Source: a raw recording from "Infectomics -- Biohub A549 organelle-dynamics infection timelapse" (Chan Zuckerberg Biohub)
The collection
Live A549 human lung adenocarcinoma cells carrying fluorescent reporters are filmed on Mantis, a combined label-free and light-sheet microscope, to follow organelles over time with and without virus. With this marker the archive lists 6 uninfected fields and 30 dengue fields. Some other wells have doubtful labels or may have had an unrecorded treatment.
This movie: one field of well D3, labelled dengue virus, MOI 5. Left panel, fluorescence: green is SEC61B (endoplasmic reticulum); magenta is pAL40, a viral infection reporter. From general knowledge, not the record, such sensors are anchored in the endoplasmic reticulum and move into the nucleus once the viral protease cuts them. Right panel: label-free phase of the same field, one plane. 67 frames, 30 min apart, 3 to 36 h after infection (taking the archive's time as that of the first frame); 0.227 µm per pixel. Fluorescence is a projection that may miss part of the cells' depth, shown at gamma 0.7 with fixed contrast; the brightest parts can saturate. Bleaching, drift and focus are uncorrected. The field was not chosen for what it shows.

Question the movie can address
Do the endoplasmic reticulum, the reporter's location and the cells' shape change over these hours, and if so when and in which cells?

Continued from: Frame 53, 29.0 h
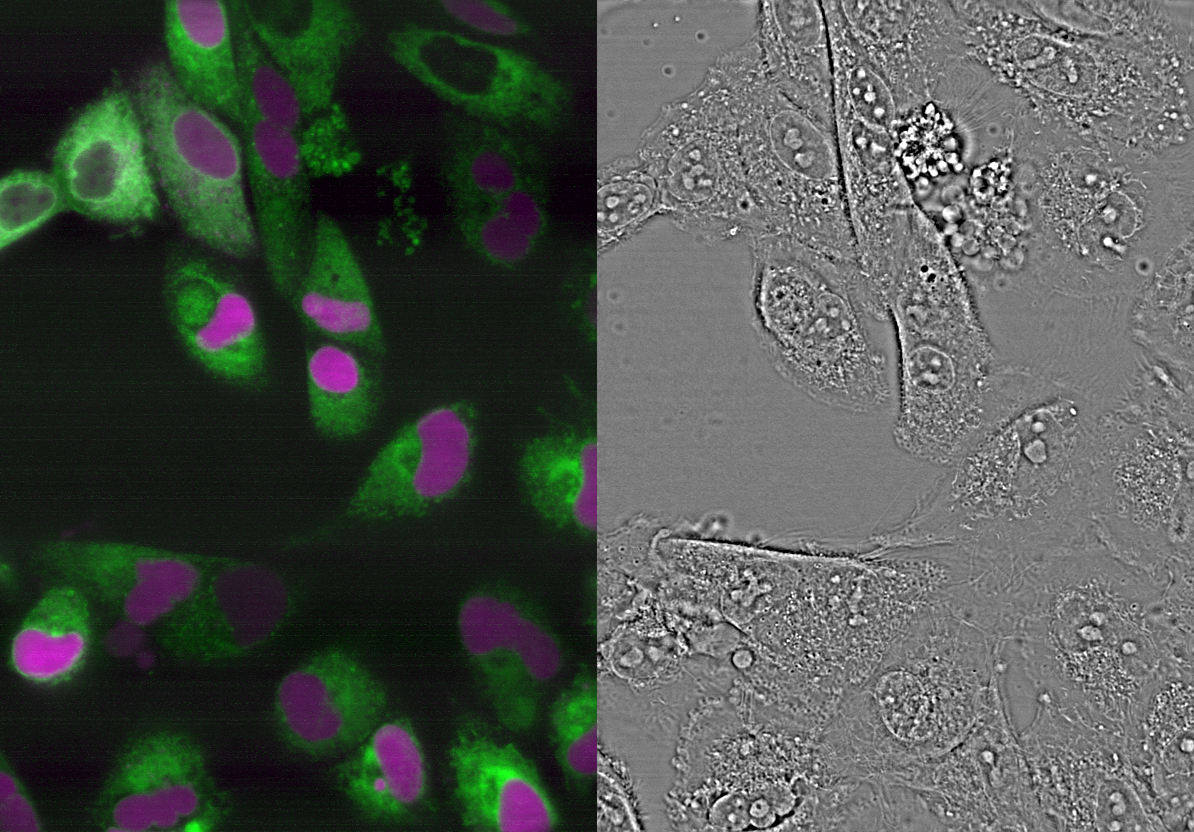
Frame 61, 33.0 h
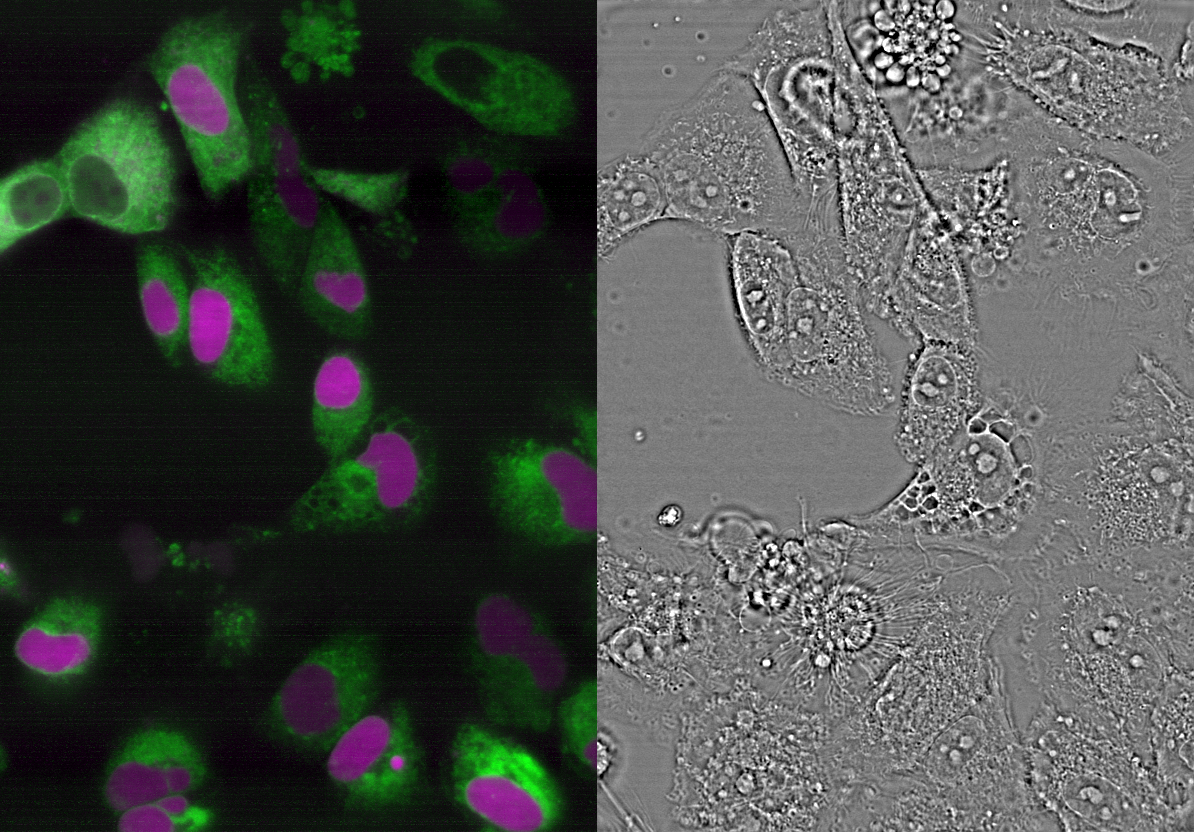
Death now reaches more cells with nuclear pAL40. The trio's upper cell, which began gaining nuclear reporter near 23 h, became a blebbing mass by 30.5 h. Behind the taut edge bordering the gap, the lower-right cell that had migrated there collapsed between 29.5 and 30.0 h. Its neighbour, the first cell to load its nucleus, was already nearly drained of pAL40 before it rounded and fragmented by 32.5 h. Late infection stress fits, but an upper-cluster cell without visible reporter also became a mass of blebs by 33.0 h. The trio's reporter-poor daughters survive, while its middle cell's cytoplasmic reporter fades beside a pAL40-rich nucleus, consistent with continued release and import.

The cell with the kidney-shaped nucleus fills with vacuoles from about 30.5 h, with SEC61B strands outlining them and a compact ER ring persisting beside the nucleus. They may be dilated ER, since ER-derived vacuoles occur in Zika-infected cells (PMC6971992), or swollen endosomes with ER squeezed between.

The sphere beside the central left cell's nucleus proves to be a living cell. It separates by 30.5–31.0 h and spreads, and its nucleus regains pAL40 from 31.5 h, by re-import or by returning to view. A corpse under degradation would not do this, so a sister that was overlying or briefly enclosed fits best.

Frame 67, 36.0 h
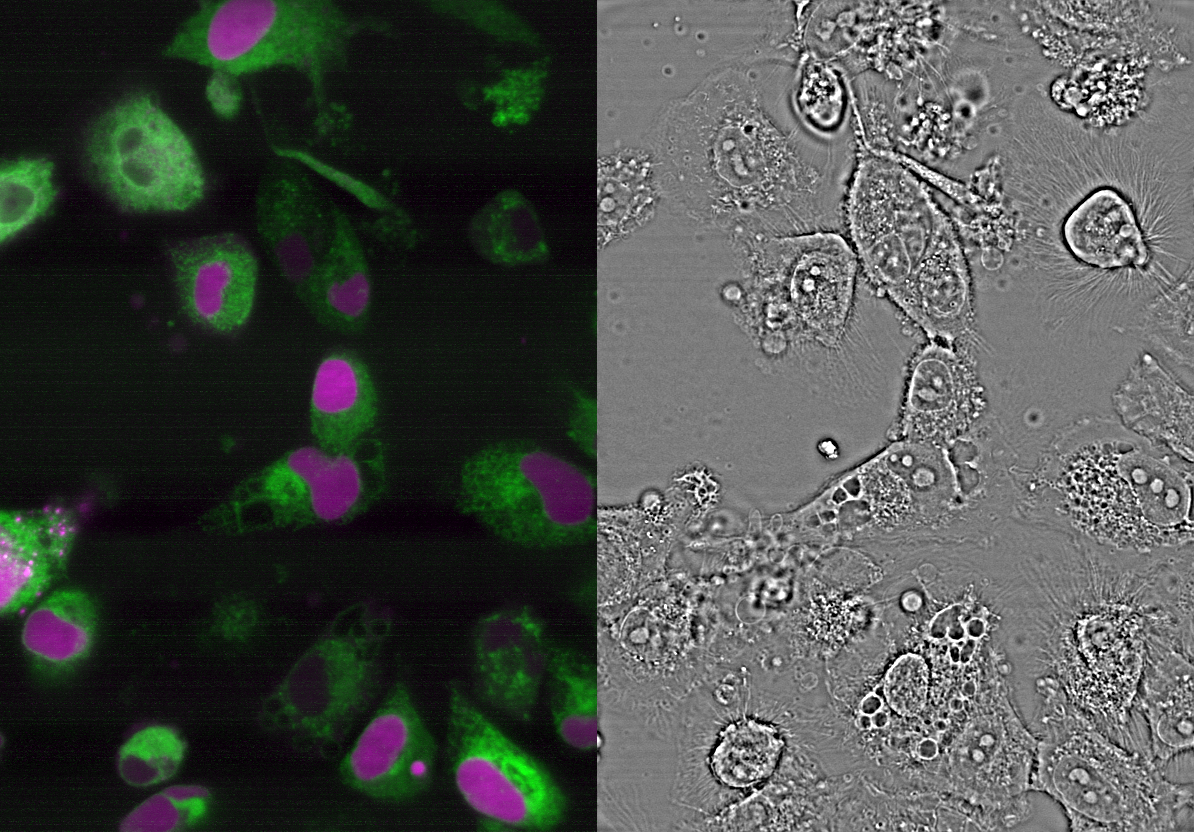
The field ends with infection-like stress spreading unevenly, as more cells die or vacuolate. The sister cell that had separated from the central left cell shrinks and blebs at 33.5 h and is debris by 34.0 h, with its nucleus still reporter-rich at the start; its partner holds its shape until 35.5 h, then contracts sharply. An upper-right cell without visible nuclear reporter collapses just as fast, so death still does not require detectable entry.

The remaining cell of the granule-rich pair becomes coarsely granular by 35.0 h and fills with SEC61B-outlined vacuoles by 36.0 h, as a long decline in its nuclear pAL40 ends near background. This recurrence makes vacuolation look like a shared stress response, through ER dilation or endosomal swelling. The nearby two-lobed cell contracts after a similar decline, probably through degradation, reduced synthesis or leakage, so a dark nucleus now cannot exclude earlier entry. The lower-left cell that had vacuolated and recovered rounds at 35.5 h with SEC61B condensed around a still-outlined lobed nucleus, which favours dying over division. The right-hand cell rounding onto retraction fibres could be doing either.

The trio's reporter-poor daughters separate yet keep excluding pAL40 at 36 h, leaving them uninfected or lagging.

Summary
These A549 cells stage dengue's translation and replication on the ER, and pAL40 is expected to report the viral protease by entering the nucleus once cut. At 3 h pAL40 was cytoplasmic and punctate, while SEC61B formed intact networks and nuclear rims. One nucleus of the granule-rich pair gained pAL40 by 6.5–8 h, the spindle cell's two nuclei gradually from about 7.5 h, and the central pair by 12.5–14.5 h; most reporter-positive nuclei were filled by 16 h. The upper-left trio lagged: one nucleus brightened from about 23 h and a second by 27–33 h, while the third cell and its daughters excluded reporter to 36 h. Cells kept migrating and dividing from 4 h onward. Mitosis dispersed nuclear pAL40, and daughters recaptured it within about an hour, as expected of an already soluble pool. ER packed and re-spread beside indented nuclei. Apoptosis-like deaths began around 25 h and spread. Three cells filled with SEC61B-outlined vacuoles, one reversibly at 24.5–29 h and two from 30.5 and 35–36 h. Several nuclei that loaded early later dimmed.

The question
The movie answers it partly. All three features change. Reporter location changes most clearly and asynchronously (compare 3, 8, 16 and 24 h), without division in the central pair. ER packing changes reversibly from about 12.5 h, and vacuolation and collapse follow from about 25 h. Cell shape changes throughout through migration and mitosis, with terminal contraction and blebbing from 25 h. Protease cleavage is now the better explanation for entry: a second dengue field (well D4) shows the same rise, whereas an uninfected field (C2) and a field whose dengue label is doubtful (D2) show no comparable filling to 36 h, even though D2's cells divide. A similar sensor entered nuclei from about 8 h in infected U2OS cells but not in mock cells (PMC9640912). Neither comparison well is a clean control, because row C differs from row D and D2's status is uncertain, and there is no viral staining. The cause of death is not settled. Upper-cluster cells with little visible reporter are uninformative about infection, and several of them died.

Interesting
1. Mitosis tests reporter solubility. Reporter-filled cells refilled daughter nuclei (17–17.5 h), whereas cells dividing before entry did not: daughters formed at 4–5 h returned only to baseline, and the trio cell's daughters still excluded pAL40 (27–36 h). Uncleaved reporter probably stays tethered to ER. Confidence is moderate, since few divisions could be compared. Test: a cleavage-resistant sensor, a protease inhibitor and a cleavage blot.

2. ER masses form and disperse beside kidney-shaped nuclei, including after division and in cells with little visible reporter; neighbouring cells can change in opposite directions at once (18–19 h). Centrosome-linked organelle packing may dent the envelope. I am confident of the reversibility, but not of the mechanism. Test: label centrosomes, microtubules and dsRNA, and depolymerise microtubules with and without virus.

3. Late stress can hide earlier entry. The first nucleus to load peaked near 10 h and lost over 80% of its signal by 31 h, before that cell died at 32.5 h; its neighbour faded and then vacuolated. Since other nuclei were still brightening, bleaching alone fits poorly; faster degradation, reduced synthesis or leakage could explain it, so end-point scoring may miss earlier entry. Vacuoles could be dilated ER, as described for Zika virus (PMC6971992), or swollen endosomes squeezing ER between them. Vacuolation is clear, but its link to infection is uncertain. Test: luminal ER and LAMP1 markers, electron microscopy, viral antigen staining and a pulse-labelled reporter.

